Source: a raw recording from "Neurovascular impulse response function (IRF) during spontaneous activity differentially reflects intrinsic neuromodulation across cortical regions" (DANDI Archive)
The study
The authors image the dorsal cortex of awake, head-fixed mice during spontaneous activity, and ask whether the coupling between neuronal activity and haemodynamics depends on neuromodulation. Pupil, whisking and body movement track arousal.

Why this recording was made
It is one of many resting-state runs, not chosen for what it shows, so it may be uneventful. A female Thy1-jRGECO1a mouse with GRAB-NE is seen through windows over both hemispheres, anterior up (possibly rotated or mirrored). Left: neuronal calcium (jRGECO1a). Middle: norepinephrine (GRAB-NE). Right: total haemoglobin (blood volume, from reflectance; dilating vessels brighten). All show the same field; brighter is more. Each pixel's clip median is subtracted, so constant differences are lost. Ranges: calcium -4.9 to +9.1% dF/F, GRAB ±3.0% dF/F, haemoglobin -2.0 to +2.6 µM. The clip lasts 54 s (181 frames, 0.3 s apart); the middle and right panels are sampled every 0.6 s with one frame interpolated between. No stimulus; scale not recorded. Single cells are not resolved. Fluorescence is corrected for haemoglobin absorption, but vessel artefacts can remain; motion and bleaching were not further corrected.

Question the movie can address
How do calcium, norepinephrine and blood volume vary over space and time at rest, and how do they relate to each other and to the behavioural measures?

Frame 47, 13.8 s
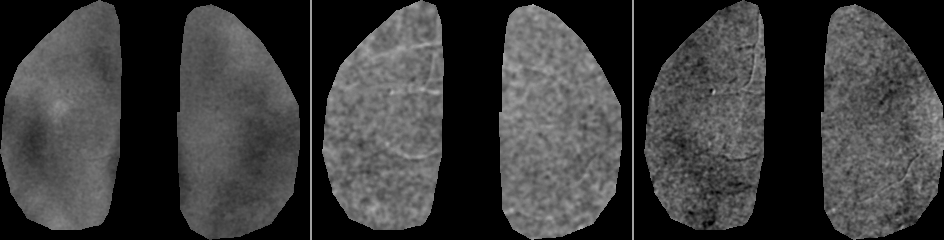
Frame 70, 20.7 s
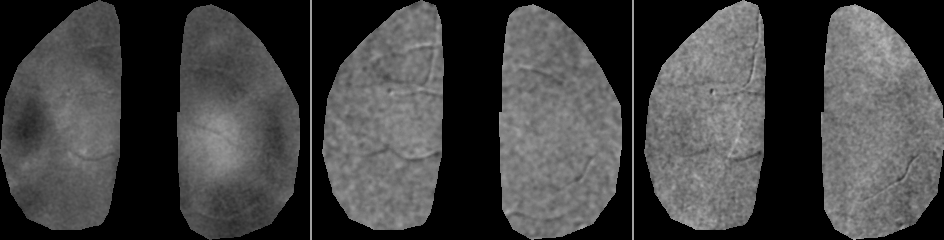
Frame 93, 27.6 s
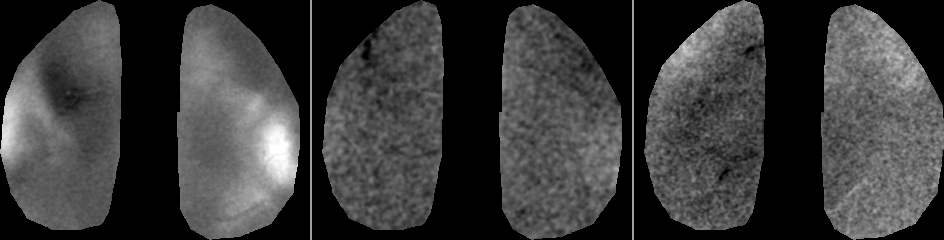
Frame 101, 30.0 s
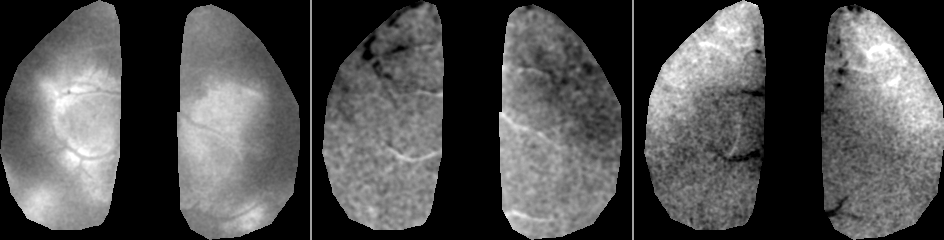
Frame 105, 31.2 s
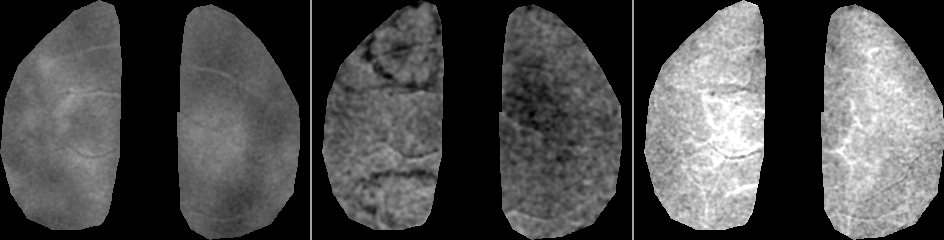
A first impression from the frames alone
One pial vessel has its own slow blood-volume course: relatively full in the first half, depleted in the second, even while neighbouring vessels and tissue fill. Seen: the vessel is a mildly bright line at 12.3, 15.3, 18.3, 20.7, 23.1, 29.1 and 30.0 s, then a dark line at 33.9 s and from 38.4 s through 52.8 s, darkest and longest at 41.4, 46.2 and 50.7 s. It was also dark at 1.5 s. It has one sign along its length, unlike the transverse vessels with paired bright and dark edges, so simple image shift explains it poorly. At 52.8 s it is still dark while surrounding tissue and crossing branches fill, and only a faint dark segment remains at 54.0 s. The notes mention the dark vessel but not its slow reversal. Inference: a pial artery may stay constricted for over ten seconds during the aroused, wide-pupil period while downstream arterioles dilate, so arousal could act on feeding arteries separately from local coupling. Against simple norepinephrine control, it is already dark at 33.9 s, before the 35.4 s GRAB-NE jump, and stays dark after GRAB-NE has fallen. It could also be a vein, or reflect slow focus drift.

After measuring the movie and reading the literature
Vein-like surface vessels shift blood signal slowly
In one resting mouse a surface vessel that looks like a vein, and more weakly its extension and a similar vessel in the other hemisphere, went from slightly blood-rich to blood-poor for about 15 seconds while most artery-like branches hardly changed; the cause is untested.

What cannot be decided comes first. There is no oxy/deoxy split, diameter or pressure measurement, so vessel type, true volume loss and cause are untested. The arousal link was tested and is inconsistent.

What is seen is one event in one clip. Haemoglobin on a medial front-to-back vessel, relative to flanking tissue, goes from +0.30 uM at 12-30 s to -0.74 uM at 38-53 s. On samples not used to place the path the step is -1.06 uM, and none of 200 re-placed paths falls as far. It drops between about 31 and 34 s, recovers partly at 36 s, then stays dark almost to the end. Image shift explains 6% of it.

The first reader called it a single vessel. That is half right. Its posterior continuation, a posterior vessel in the other hemisphere and one branch there also step down; a fourth weaker piece does not exceed its null. So 4 of 5 segments agree, the trunk 2-6 times more strongly than the others. In a segmentation blind to the step, only 4 of 22 segments fall by more than 0.2 uM, and two of those are the trunk itself.

Five artery-like branches, which fill at 54 s, change by -0.01 to -0.23 uM. One overlaps the weaker vein-like segments, and two filling segments fall by about 0.4 uM at 38 s in a sliding window. I infer that the trunk is a vein, because the trees converge posteriorly, do not join the filling network, and the trunk is interrupted where a filling vessel crosses it.

Pupil correlates -0.49 with the trunk and movement 0.0. In another clip of the same mouse, 3 of 3 segments of the same-position tree brighten as the pupil widens. In another mouse, 3 of 3 chosen vein-like segments darken around a movement and pupil event, but mostly recover in about 10 s. Sustained down-steps at some time are common: 48 of 94 segments in the other five movies.

A venous haemoglobin change is the best explanation. Oxygenation read as volume is a serious rival, since the estimate uses two wavelengths with fixed pathlengths and the corrected norepinephrine map also darkens there. Median subtraction cannot create the step, but a 54 s excerpt may have caught a slower fluctuation.

The nearest paper opened reports early, brief haemoglobin falls in large draining veins at locomotion onset (PMC11931294). All that is left as new is one longer event without an identified locomotion trigger. The source paper could not be read.

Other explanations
1. Arousal-constricted pial artery (first reader), about 12%. For: pupil wider in the second half; the trunk dominates; posterior cerebral artery branches also enter from behind. Against: 5 of 5 artery-like branches step little; sign reverses in the other clip. Not excluded.
2. Venous oxygenation read as volume, 15-20% as main cause. HbT uses 525 and 625 nm with fixed pathlengths and a per-pixel baseline. For: corrected GRAB-NE also darkens on the trunk (-0.16% dF/F, about 3 null SD; calcium under 1 SD). Cannot be run from HbT alone.
3. Shift, tilt or local focus, about 5%. Against: single-signed profile, motion R2 0.06, a transverse vessel stepping the opposite way (+0.39 held-out). Local tilt untested.
4. Slow average of tissue blood volume, or decay after the 31 and 36 s filling, about 10%. For: whole-field low-passed r 0.52-0.57; two filling segments fall at 38.4 s. Against: draining territory r at most 0.28.
5. Noise or selection, under 2% for the trunk (0 of 200); higher for the weak branches.

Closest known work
Nearest paper opened: PMC11931294 (Eyre et al. 2025). Same: awake mice, widefield HbT falls in large draining veins while arteries fill; it discusses intracranial pressure and cites sharp vein constrictions seen by others without behavioural correlation. Different: locomotion-triggered (2343 events), early and brief. Left as new: only the duration of about 15 s, without an identified locomotion trigger, in one event. PMC7758068 (opened): slow arteriole, not vein, changes in sleep. PMC11177117 (opened): the imaging method. PMC4181491 (not opened; hit): dural vessels constrict in locomotion. Huo et al. 2015 on venous volume in locomotion: seen only in reference lists.

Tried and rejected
Image-shift regression (R2 0.06); antisymmetric edge test; random-segment null; held-out mask; held-out re-placed-path null; whisking and body movement (both 0.0); low-passed regional HbT (territory r at most 0.28). My first paths were snapped to maps made from the same data, which biases them; a check repeats them held-out and unsnapped, and only the left lateral branch fails. The first crop of 16137823 was wrong; corrected in a check (3 of 17 down-steps). Fast oscillation (peaks about 0.2-0.4 Hz) not interpreted, since 0.6 s sampling can alias breathing. Clip processing: subtracting each pixel's clip median sets what counts as bright or dark but cannot create a step; interpolation is excluded because true samples were used in the step tests; the 54 s excerpt of a 600 s run may have caught part of a slower fluctuation, and the dark state runs to nearly the clip's end.

